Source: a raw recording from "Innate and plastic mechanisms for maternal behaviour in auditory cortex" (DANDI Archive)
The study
Isolated mouse pups emit ultrasonic distress calls, and virgin females can learn to retrieve them while co-housed with a mother and litter. The authors imaged excitatory or inhibitory neurons in auditory cortex of female mice during tones, pup calls and calls morphed in tempo, to ask how much call sensitivity is innate and how pup experience and oxytocin shape it.

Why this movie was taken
It belongs to a series following mouse NV43 (C57BL/6 virgin female), tested for retrieval every 12 hours during co-housing. This session came after she had begun to retrieve; the exact delay is not given. Excitatory neurons carry a calcium indicator (type not recorded); a cell brightens as calcium rises with firing. Prototypical calls (most common interval between syllables) and non-prototypical calls were played; the session name lists j1a, j8a and j3a (j8a prototypical), but sound times are not stored. One grey panel, in vivo; scale not recorded; may be rotated or mirrored. 232 frames, about 0.26 s apart, 0 to 59.14 s, an excerpt (raw frames 349-582 of 1220). A 3-frame running mean (0.8 s) and slight smoothing blur fast changes; contrast is fixed; motion and bleaching are uncorrected.

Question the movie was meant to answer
Which excitatory cells, if any, change brightness during a session of pup-call playback, and when?

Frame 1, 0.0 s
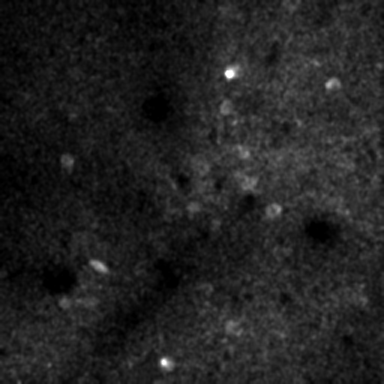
Excitatory neurons in the auditory cortex of a living female mouse carry a calcium indicator here. In such cells, sound reaches the cortex largely through the auditory thalamus and neighbouring cortical cells; when summed input drives spikes, voltage-gated channels let calcium in, and the indicator brightens within a fraction of a second, then fades more slowly as calcium is pumped out. Local inhibition normally keeps these responses sparse. This virgin female has begun retrieving pups, so the session probes which cells respond to calls at natural and altered tempos, a preference thought to be shaped by pup experience and oxytocin.

At this moment most of the population looks quiet: only a scattering of somata stand above a dim haze of neuropil, the mesh of dendrites and axons. One soma has a dim centre inside a brighter rim, as expected when the indicator stays out of the nucleus. Two small, intense bodies and a spindle-shaped one lack that ring; they may be active, but overfilled or unhealthy cells, or processes cut by the focal plane, would look similar, and one frame cannot separate firing from high expression. The unlabelled dark gaps are probably blood vessels, with the broad dim band perhaps the shadow of a vessel above.

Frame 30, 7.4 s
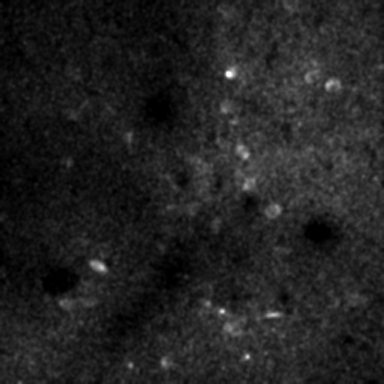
Individual neurons are firing at different times while most of the population stays quiet. The spindle-shaped cell beside the vessel brightens sharply from about 3.3 s, peaks near 4.9 s, then fades almost to its earlier level by 7.4 s. A rise lasting over a second probably reflects repeated spikes adding calcium faster than pumps remove it; the decline suits firing that slowed or stopped. The small upper body dims until about 3.1 s and then rises within half a second of the spindle cell, peaking near 4.5 s, so it too is active rather than merely overfilled. The lower-edge body instead dims over the first few seconds, as if its activity began before this excerpt.

From about 5.6 s several small spots and a thin streak light up together, peak near 6.5 s and then decline in step. Their courses are almost identical although they lie well apart, so they are probably branches of one neuron cut by the focal plane and carrying calcium from the same spikes; a shared input to several cells could look similar. Steady ring-shaped somata and an unchanged neuropil pattern argue against refocusing. A soma in the upper region brightens about a second later. Without sound times, none of these can be called a response to pup calls.

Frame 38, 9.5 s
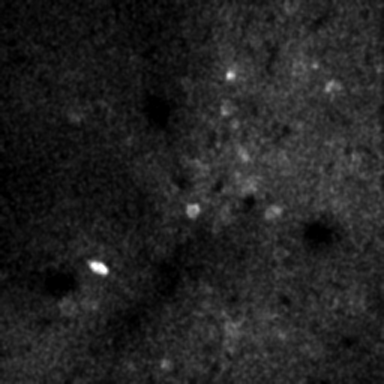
The spindle-shaped cell beside the vessel fires a second bout: its calcium is already climbing by 8.2 s and stays high at 9.5 s. A ramp this long probably means spikes arriving faster than pumps can clear the calcium, and its recurrence strengthens the case for a living, active neuron rather than an overfilled one. A second neuron, the round soma just below the two central vessels, joins about a second later. It is barely visible at 9.2 s and a clear soma with a dimmer nucleus by 9.5 s, a rapid onset that suits a fresh burst. The staggered starts suggest the two cells are not simply following one shared drive.

Meanwhile the dendrite-like spots and streak fade together over about two seconds and are nearly gone by 8.7 s, and the upper soma that brightened after them fades at a similar pace. A smooth decay like this, in tissue that is still steady, is what calcium clearance would produce. The tissue does shift slightly from about 9.2 s, after that fade, so motion could touch the round soma's outline but hardly its rise or the spindle cell's.

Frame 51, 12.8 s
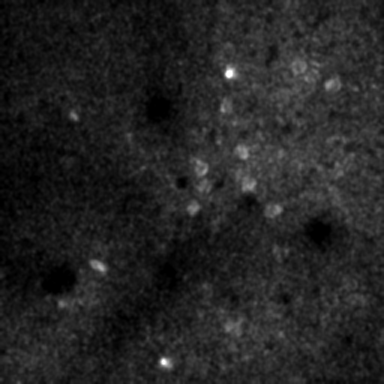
Activity passes from one pair of neurons to another. The round central soma peaks near 10.0 s and then fades to a plateau, while the spindle-shaped cell loses calcium in two steps, holding level from about 10.5 to 11.5 s before falling again, as if a little more firing briefly kept pace with the pumps. As they fade, the two small bodies near the upper and lower edges brighten together between 10.0 and 10.5 s, are strongest near 11.3 s, and then partly decay. Most neighbouring somata barely change during that rise, so a focal shift is unlikely to explain it. The two bodies may share an input, perhaps sound or an internal network event, but one coincidence without sound times cannot show which.

By 12.8 s several ring-shaped somata near the central vessels and in the upper region begin to stand out. Their neighbours and the vessel gaps hold steady, and the tissue has settled after its small sideways shift near 10 to 11 s, so weak co-activation is likelier than refocusing.

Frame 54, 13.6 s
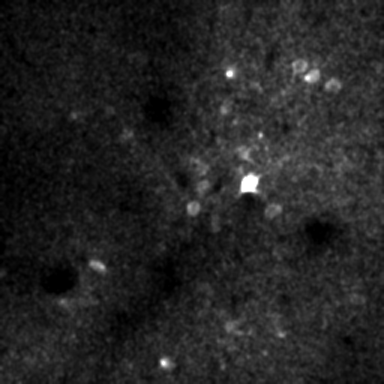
A neuron abutting one of the central vessels fires the strongest burst so far, and several other cells rise with it. Its soma is faint at 12.8 s, clearly brighter at 13.1 s, and beyond the top of the display range by 13.3 and 13.6 s. Such a climb probably reflects a dense volley of spikes letting in calcium faster than pumps clear it. Frame averaging could spread an even more abrupt onset over this interval, and clipping hides the peak.

In the upper row of three, the middle soma takes off in the same half second and peaks near 13.3 s, most intensely at one edge. The left ring and two somata by the central vessels rise more weakly, and the neuropil brightens by about a tenth. Many neurites therefore carry more calcium at this moment, so a shared input or brief network event is plausible. The right cell of the row and other somata nearby stay level, so refocusing is an unlikely cause and recruitment is selective.

A fine spot and faint beads light up near the vessel-side soma on the same time course. They may be its own neurite, carrying calcium from the same spikes, though continuity is not resolved.

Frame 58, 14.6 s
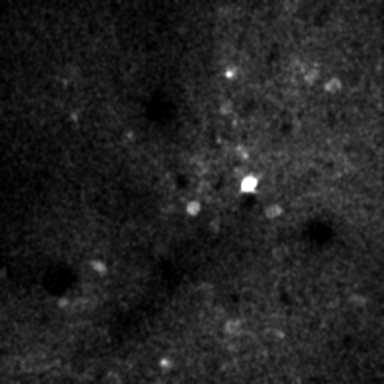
The neuron beside the central vessel still holds a heavy calcium load a second after its burst, while the cells that rose with it are already recovering. Its soma stays clipped through 14.6 s, but the saturated area has shrunk by about a quarter since 13.8 s, so pumps are probably beginning to outpace calcium entry. The fine spot and beads near it fade by 13.8 s and are close to gone by 14.3 s. Thin processes have more membrane per volume than somata, and this geometry can change how fast calcium decays [PMC4107854], so they could still belong to this cell, but the mismatch weakens that link.

The round central soma fires again: it climbs from 13.6 s, rises by about three quarters by 14.1 s and its dim centre fills in, then starts to fall. It comes in roughly a second after the vessel-side burst, too late for a single direct synaptic step.

In the upper row, the left ring dissolves and the middle cell falls steadily from its 13.3 s peak while the right cell persists. Steady surroundings make this look like calcium clearance, so the middle cell's brightening was probably real firing.

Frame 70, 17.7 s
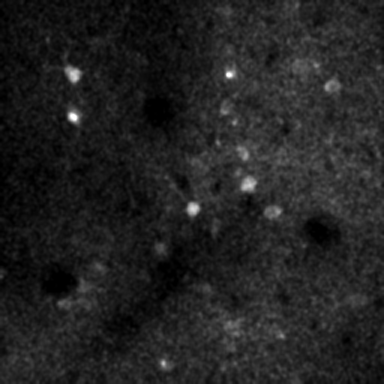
Two neurons in a previously quiet patch fire within about half a second of each other. The upper soma is barely visible at 16.6 s. By 17.2 s it is bright, with thin processes, probably dendrites, lit alongside it, as expected if spikes spread back into them and open calcium channels there. By 17.7 s these have mostly faded while the soma stays bright, which fits faster clearance in thin processes, though focus may contribute. The compact body below is still faint at 17.2 s but intense at 17.7 s. One may help drive the other, or both may share an input, but this lag alone shows neither.

The vessel-side neuron clears its calcium gradually, from clipped at 14.6 s to moderate by 17.7 s, so its firing has probably slowed or stopped. The round central soma instead dips to about 15.1 s, rebounds within half a second and then holds a plateau, so it fires again and probably keeps firing. The small upper body also strengthens between about 15.6 and 16.4 s. The spindle-shaped cell nearly fades out; the tissue jolts slightly near 16.5 s, which may exaggerate that loss.

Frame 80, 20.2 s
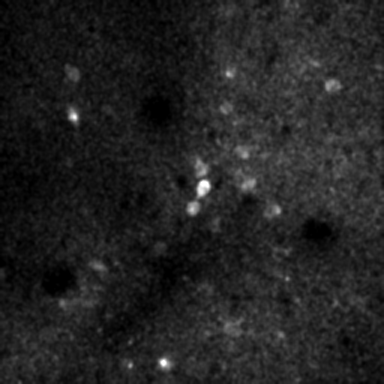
The central cluster becomes the site of the newest firing. The round soma just below the two central vessels rises first, from 18.7 s to a peak near 19.5 s. As it starts to fade, the soma between those vessels fires its first burst of the excerpt: it is barely visible at 19.5 s, a clear ring at 19.7 s and intense by 20.2 s, suggesting a rapid spike volley. The soma just above it brightens more modestly at the same moment. Shared local input or direct excitation could link them, but spillover of light could add to the weaker change.

Earlier, the spindle-shaped cell fires a third bout, peaking near 18.9 s and fading by 20.2 s, so it repeatedly fires and recovers. The pair that fired around 17 s now decays: its upper soma is almost back to faint, while the compact body falls until about 19.4 s and then partly recovers, as if a few more spikes arrived. The small body near the lower edge re-brightens from 20.0 s while its upper counterpart is still dim, so the two do not start in step here.

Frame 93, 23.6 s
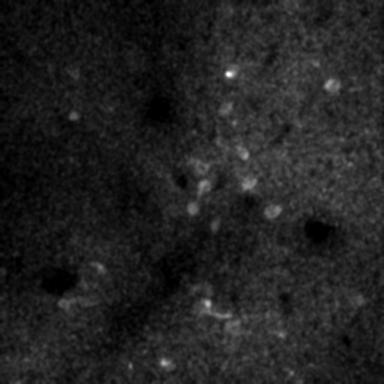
A neurite, probably a dendrite, loads with calcium in the lower region. It is faint at 22.5 s, clearer at 23.0 s, and by 23.6 s forms a curved thread with a bright spot at one end. In a dendrite, back-propagating spikes or strong local synaptic input could open calcium channels, but the movie shows no soma clearly joined to it. The neighbouring ring-shaped soma and most others barely change and the tissue is steady, so a real calcium rise is likelier than a focal shift.

The soma between the central vessels loses most of its burst signal by 22.0 s and then levels off, and the compact body from the 17 s pair fades over about two seconds, as expected when pumps clear calcium after firing slows. The small upper body re-brightens from 20.5 s, only about half a second after its lower-edge counterpart. It peaks near 21.0 s, dips, and fires again near 22.5 s, while the lower body simply declines to 23.6 s. A shared first input is still possible, but the upper body's second rise is its own.

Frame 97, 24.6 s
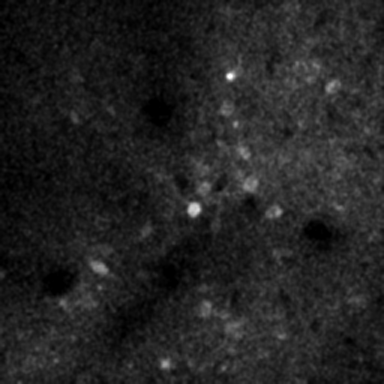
Two neurons begin firing almost together. The round soma just below the one between the central vessels is moderate through 24.1 s, slightly brighter at 24.3 s and intense across its whole profile by 24.6 s, so a burst of spikes is probably loading it with calcium. Its upper neighbour dims slightly meanwhile, which argues against refocusing or a drive shared by the whole cluster. The elongated soma beside the lower vessel, apparently the spindle-shaped cell, fills out from a faint arc by 24.3 s and brightens further, suggesting a fourth bout. The pair may share an input, but one coincidence cannot show it.

The curved neurite fades from 24.1 s and is nearly gone by 24.6 s, while its bright end gives way to a dim, soma-like outline. Calcium clearance could contribute, but a faint ring emerges in the upper region and vessel edges change too, so a focal shift probably explains part of its disappearance, and may exaggerate the spindle cell's rise.

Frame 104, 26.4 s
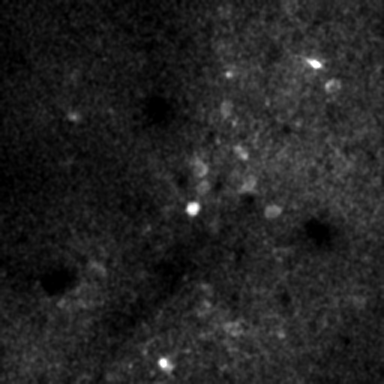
A neuron or thick neurite in the upper region fires the most abrupt burst of this interval. Nothing bright marks the site at 25.1 s, a small intense spot does at 25.6 s, and by 25.9 s a clipped, spindle-shaped body has a thin process tapering from one end. Calcium in both body and process suggests spikes spreading into a dendrite. The large soma beside it stays level and the tissue is steady, so the sudden appearance is firing rather than refocusing.

The small lower-edge body also re-brightens by 25.6 s and intensifies by 25.9 s, while its upper counterpart goes on fading, so these two do not share a drive here. The compact body from the 17 s pair brightens weakly near 25.3 s and fades again, and the soma above the round central one lifts slightly by 26.4 s. These close onsets allow shared input without proving it.

The round central soma clips by 24.8 s and stays heavily loaded with calcium. The spindle cell by the lower vessel falls to a faint arc by about 26 s, so its firing probably stopped.

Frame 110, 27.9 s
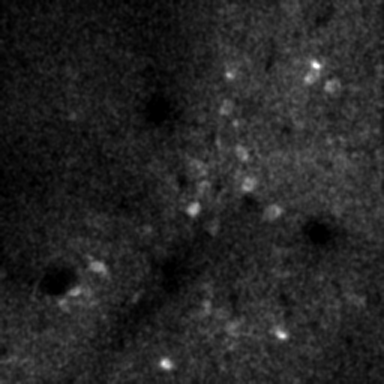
Several neurons begin to fire as earlier bursts run down. A small body in the lower region loads calcium steadily from about 26.9 s and is intense by 27.6 s, a climb that suits repeated spikes. Beside the lower-left vessel, the elongated cell, apparently the spindle cell, begins to fill by 27.6 s and is clearly brighter at 27.9 s, perhaps starting a fifth bout. A second small profile at the vessel wall lights up with it, from almost nothing. A thin rim also sharpens around that vessel as the tissue begins to move, so motion may exaggerate this pair, but both gain too much brightness for that alone.

The central round soma falls from clipped to moderate, and the lower-edge body dims more gently, as expected when firing slows and pumps clear calcium. The upper burst's tapering process fades by about 26.9 s while its body stays intense, fitting faster clearance in thin processes. A soma just beneath it emerges by 27.6 s and strengthens by 27.9 s. The larger neighbouring cell stays level and the tissue is still steady at its onset, so this too is probably weak firing.

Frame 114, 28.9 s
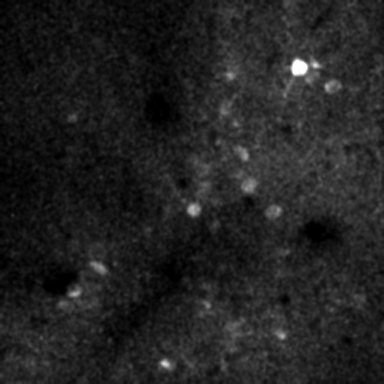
A neuron in the upper region, beside the body that fired near 26 s, launches one of the strongest bursts so far. Nothing marks its soma at 27.9 s; a clear ring appears at 28.2 s, intensifies by 28.4 s while its centre stays dim, and is almost entirely clipped by 28.7 s. The ring suits calcium rising around a nucleus with little indicator; the later filled centre may be light spilling from the saturated cytoplasm, so it does not show nuclear calcium rising. A thin process lights by 28.4 s and joins the soma by 28.7 s. It is probably a dendrite loaded by back-propagating spikes, a firmer soma-to-process link than earlier candidates offered.

The neighbouring small body fades meanwhile, so the two do not burst together, although delayed excitation remains possible. The small lower-region body also loses calcium, and the spindle cell thins after 28.4 s, suggesting its fifth bout was brief, though refocusing may contribute. Most other somata change little, so this burst is not population-wide.

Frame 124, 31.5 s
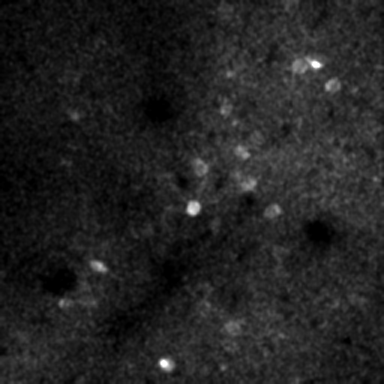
The small body beside the upper soma fires again just as that soma recovers from its own burst. It stays dim through 31.0 s, then is intense and spindle-shaped by 31.5 s, nearly three seconds after its neighbour's peak, a lag too long for simple monosynaptic excitation. The soma itself leaves saturation gradually: its process is gone by 29.4 s, a ring with a dim centre returns by 30.2–31.0 s, and only a faint outline remains at 31.5 s. The returning ring supports the earlier view that the filled centre came largely from saturation and spillover, while the early loss of the process fits faster clearance in thin dendrites.

The lower-edge body re-brightens by 29.4 s and climbs to a peak near 30.7 s, so it is probably firing repeatedly. The spindle cell dims until about 30.2 s, then brightens by 30.7 s, perhaps a sixth bout. The round central soma nearly doubles in brightness between 30.2 and 31.5 s, a further burst, and the soma above it lifts weakly at the same time. Other somata hold steady, so the pair may share a local input.

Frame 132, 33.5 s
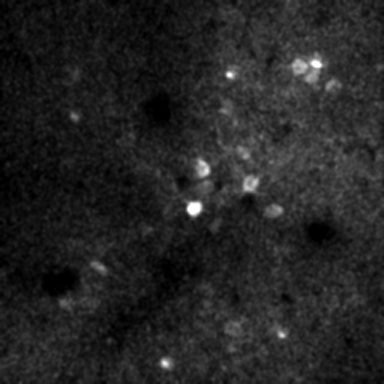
Several separate neurons load with calcium almost together, the most synchronous episode so far. The round central soma first dims until about 32.8 s, then rebounds by 33.3 s and clips at 33.5 s. By then the soma above it, near the central vessels, and the vessel-side neuron across from it have brightened sharply, the upper ring-shaped soma has returned, already clear at 33.3 s, and the soma beneath the upper small body is rising too. Such quick rises suggest spike bursts. The cells are spread apart, while other somata between and beside them stay level, so refocusing is unlikely.

Four of these cells, the vessel-side neuron, the upper ring, the soma beneath the small body and the one above the round soma, also rose together near 13.1 s. That recurrence makes a shared sensory or network input more plausible, perhaps a call, though two coincidences without sound times cannot establish it.

Two small bodies had started sooner: one in the lower region appears by 32.3 s, peaks near 32.8 s and fades, while one in the upper-middle region is intense from 32.8 s. The spindle cell and lower-edge body decline, so activation remains selective.

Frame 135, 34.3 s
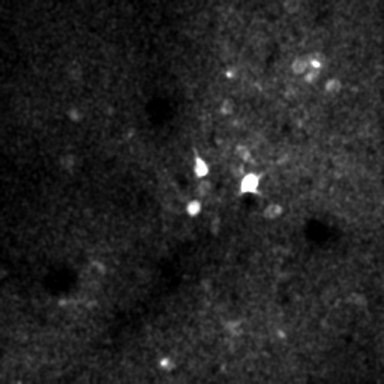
Two of the neurons recruited at 33.5 s escalate into strong bursts while the others fall back, so the synchronous episode was brief for most cells. The soma bordering a small central vessel jumps from a ring with a dim centre to fully clipped by 33.8 s. The one above the round central soma climbs almost in step, bright by 33.8 s and clipped across most of its body by 34.1 s. Matching onsets to within one frame fit a common drive, but clipping and frame averaging hide any difference in their spike trains.

Thin processes taper from both cells, clearest by 34.3 s, and are probably proximal dendrites loaded by back-propagating spikes. The vessel-side cell's lower extensions follow the vessel wall, so they could instead be cytoplasm moulded against it.

The round central soma dims slightly, and the upper ring-shaped soma fades, as expected when pumps outpace calcium entry; the small lower-region body is further along the same decline. The spindle cell thins to a faint arc. The oval soma beyond the vessel stays at a constant brightness, so these losses are not a general change of focus.

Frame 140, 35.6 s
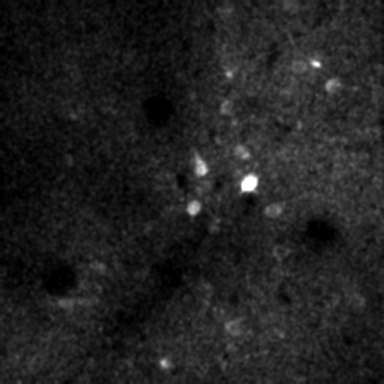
The network is recovering: no neuron launches a clear new burst, and most cells recruited around 33.5 s are clearing their calcium. The soma above the round central soma leaves saturation by about 35.1 s and keeps dimming, while the round soma falls more gently to a moderate level, as expected when firing slows and pumps outpace entry. The small upper-middle body fades too.

The vessel-side neuron stays clipped at its core through 35.6 s, but the clipped area has shrunk by about a quarter since 34.3 s, so its load is falling from a higher peak rather than being held up. Its upper process is nearly gone by 35.1 s and its lower extensions retract toward the soma outline. Thin compartments probably clear faster, though neurites or thin cytoplasm along the vessel could both behave this way.

In the upper region, the ring-shaped soma and the one beneath the small body fade smoothly, yet that body stays intense. Their neighbour holds steady and the tissue is still, so these are probably ordinary calcium decays, with the small body carrying a larger load or firing longer.

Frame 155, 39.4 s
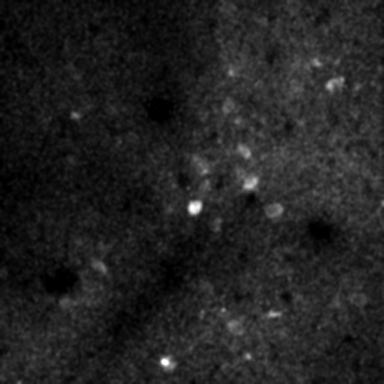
The round central soma starts another strong burst while its neighbours are still recovering. It holds a moderate level through 36.9 s, is clipped by 37.4 s and stays heavily loaded to 39.4 s, so firing probably continues or calcium enters about as fast as pumps remove it. The spindle cell begins to fill slightly earlier, peaks near 37.4 s and then fades. The lower-edge body also brightens at 37.4 s, dips, and is intense again by 39.4 s. A shared input could reach all three, but their different courses point to separate spike trains.

The vessel-side neuron now leaves saturation, shrinking from 36.9 s and reaching a moderate level by 38.9 s, so the earlier burst has probably slowed or ended. The soma above the round cell is nearly faint by 38.1 s, and the small upper body finally loses most of its calcium.

At 39.4 s a short streak and a spot brighten in the lower region, at the sites where they lit up together near 6 s. The same set of profiles returning together suggests that one neuron's branches are firing again, rather than a chance slice through other tissue.

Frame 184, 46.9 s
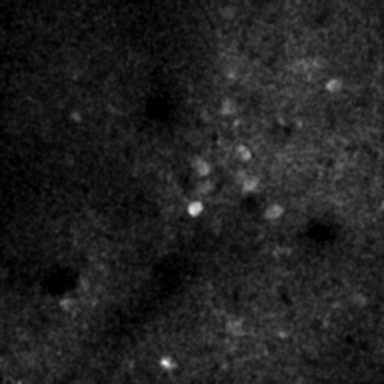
The round central soma keeps firing in volleys as a brief wave of dendritic and weaker somatic activity passes. Its calcium falls to a moderate level by 40.7 s, clips again by 42.0 s, stays high through 43.0 s, declines to 46.3 s, and is climbing once more at 46.9 s. Each rebound suggests a separate volley, with pumps regaining ground between them. The lower-edge body surges from 39.4 s, stays near its peak from 40.2 to 41.5 s and fades slowly, so the two follow different courses.

The lower-region streak and spots peak near 39.9 s and decay together within about a second and a half, and a fine beaded process leads from the lower-edge body as it surges, probably its own dendrite. Two somata higher up follow, peaking near 40.4 s. Neighbours are steady until a sideways slip near 41.2 s, after these rises, so they are probably real calcium transients.

Near 45 s a smaller group rises within about a second: a ring-shaped soma and the profile near the lower-left vessel, the small lower-region body and the soma beneath the upper small body. The soma above the round cell then brightens to 46.3 s and falls back. The vessel-side neuron keeps losing calcium and the spindle cell nearly disappears.

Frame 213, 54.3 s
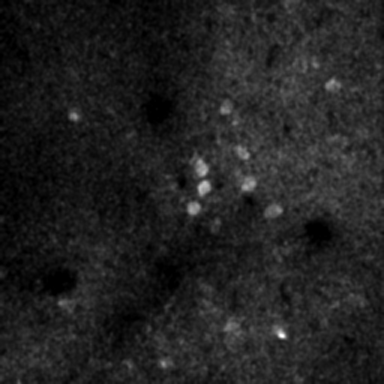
Firing moves within the central cluster. The round soma bursts twice more, peaking near 47.1 and 49.9 s. As it declines, the soma between the two central vessels takes over: barely visible at 49.4 s, a clear ring at 50.7 s, clipped by 51.7 s and moderate from 53.0 s, as expected for a spike volley followed by calcium clearance. The soma above rises with it from 50.4 s, peaks near 50.9 s and fades. Onsets within a second of one another fit local excitation or shared input, but the movie cannot separate them.

The small lower-region body, active near 27.6 and 32.8 s, climbs from 51.5 s and jumps near 53.0 s. The vessel-side neuron rises moderately to 53.5 s, and by 54.3 s all three stacked central somata are bright, the round one having rebounded. The tissue jolts slightly near 53.5 s, but these signals outlast it, so a brief shared activation is plausible. The compact body from the 17 s pair brightens by 54.3 s.

The lower-edge body keeps fading. The curved neurite seen near 23.6 s lights up again around 49 s, so it is probably a real active process. Without sound times, none of this can be tied to calls.

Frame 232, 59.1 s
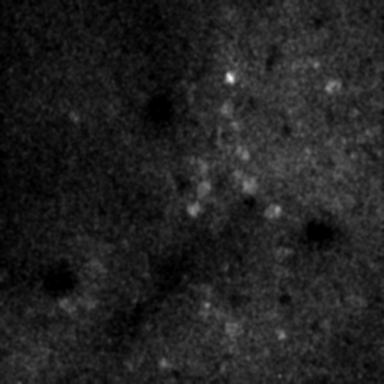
The central cluster clears its calcium together, and a single upper neuron then fires. The three stacked somata, all bright at 54.3 s, dim by 55.0 s and further by 55.8 s, as expected when firing stops and pumps outpace entry. Somata across the vessels hold nearly steady, so refocusing alone is unlikely. The round soma is faintest near 57.6 s, then partly recovers, from weak firing or focus.

The compact body from the 17 s pair peaks near 54.8 s and then declines gradually. The lower-region body dips by 55.8 s, rebounds at 56.6 s, then fades, suggesting one more brief volley. The curved neurite's bright end lights up in the same second, peaking near 56.4 s, and decays more slowly, so the two may share an input or an afferent source, though one coincidence cannot show it.

The small upper body is barely visible through 57.6 s, a faint spot at 58.4 s and intense by 59.1 s, probably a rapid spike burst, as nearby somata do not brighten with it. The excerpt ends with sparse, staggered firing, and no cell can be assigned to a call.

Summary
Auditory cortical excitatory neurons combine thalamic and local input. Spiking opens calcium channels, so the indicator brightens until pumps clear the calcium. Most of the population stayed quiet while a few neurons fired in staggered bouts. The round central soma was the most persistent, bursting about a dozen times from 9.5 s to 49.9 s. The spindle-shaped cell beside the lower-left vessel peaked near 4.9, 9.5 and 18.9 s, with smaller rises up to 37.4 s. Against this background some cells rose together. At 13.1 s and again at 33.5 s the vessel-side neuron, the upper ring-shaped soma, the soma beside it and the one above the round soma brightened within about a second, though in different proportions. An upper small body and its ring-shaped neighbour fired successively near 26 and 28.7 s. A scattered set of probable dendrites lit in unison near 6.5 and 39.9 s. By 55.8 s the central cluster had dimmed, and a single upper neuron was bright at 59.1 s. Activity was sparse, probably reflecting selective input and inhibition, though inhibitory cells were not imaged.

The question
The movie answers this partly. It clearly shows that some excitatory cells change brightness and when: the vessel-side neuron (from 13.1 and 33.5 s, weakly at 53.5 s), the round central soma (peaks include 10.0, 14.1, 19.5, 25.1, 31.5, 33.8, 37.6, 42.0, 47.1 and 49.9 s), the soma above it (34.1 s, with weaker rises), the soma between the central vessels (20.2 and 51.7 s), the upper small body and ring-shaped soma (26 and 28.7 s), the pair near 17.5 s, and two small bodies near the upper and lower edges. Several weaker rises are probably real too, because neighbouring somata stay level through them; only those coinciding with brief tissue jolts, such as near 28.4 and 53.5 s, remain uncertain. The movie does not show whether calls caused any change, or whether prototypical calls were preferred; that needs sound times and repeated trials.

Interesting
1. The vessel-side neuron burst twice, about 20 s apart, each time with the same three weaker partners and most strongly with the soma beneath the upper small body. They may share an input, perhaps a sound, or belong to a recurrent local group. The recurrence is seen, but two events are few; in another recording of this mouse the vessel-side cell also fired without some of them. Aligning the whole session to sound times would tell.

2. Scattered spots and a streak in the lower region rose and fell almost identically at 6.5 and 39.9 s. They are probably branches of one neuron whose soma lies outside the plane; several cells receiving one input would look similar. I favour one neuron. A structural z-stack would show whether the branches join.

3. The small upper- and lower-edge bodies moved together until about 17 s but not later, with no overall correlation. Their drive may be shared only intermittently, or the early match may be chance. I have low confidence in any lasting link; correlations across the full session, tested against shuffled traces, would show whether it is real.

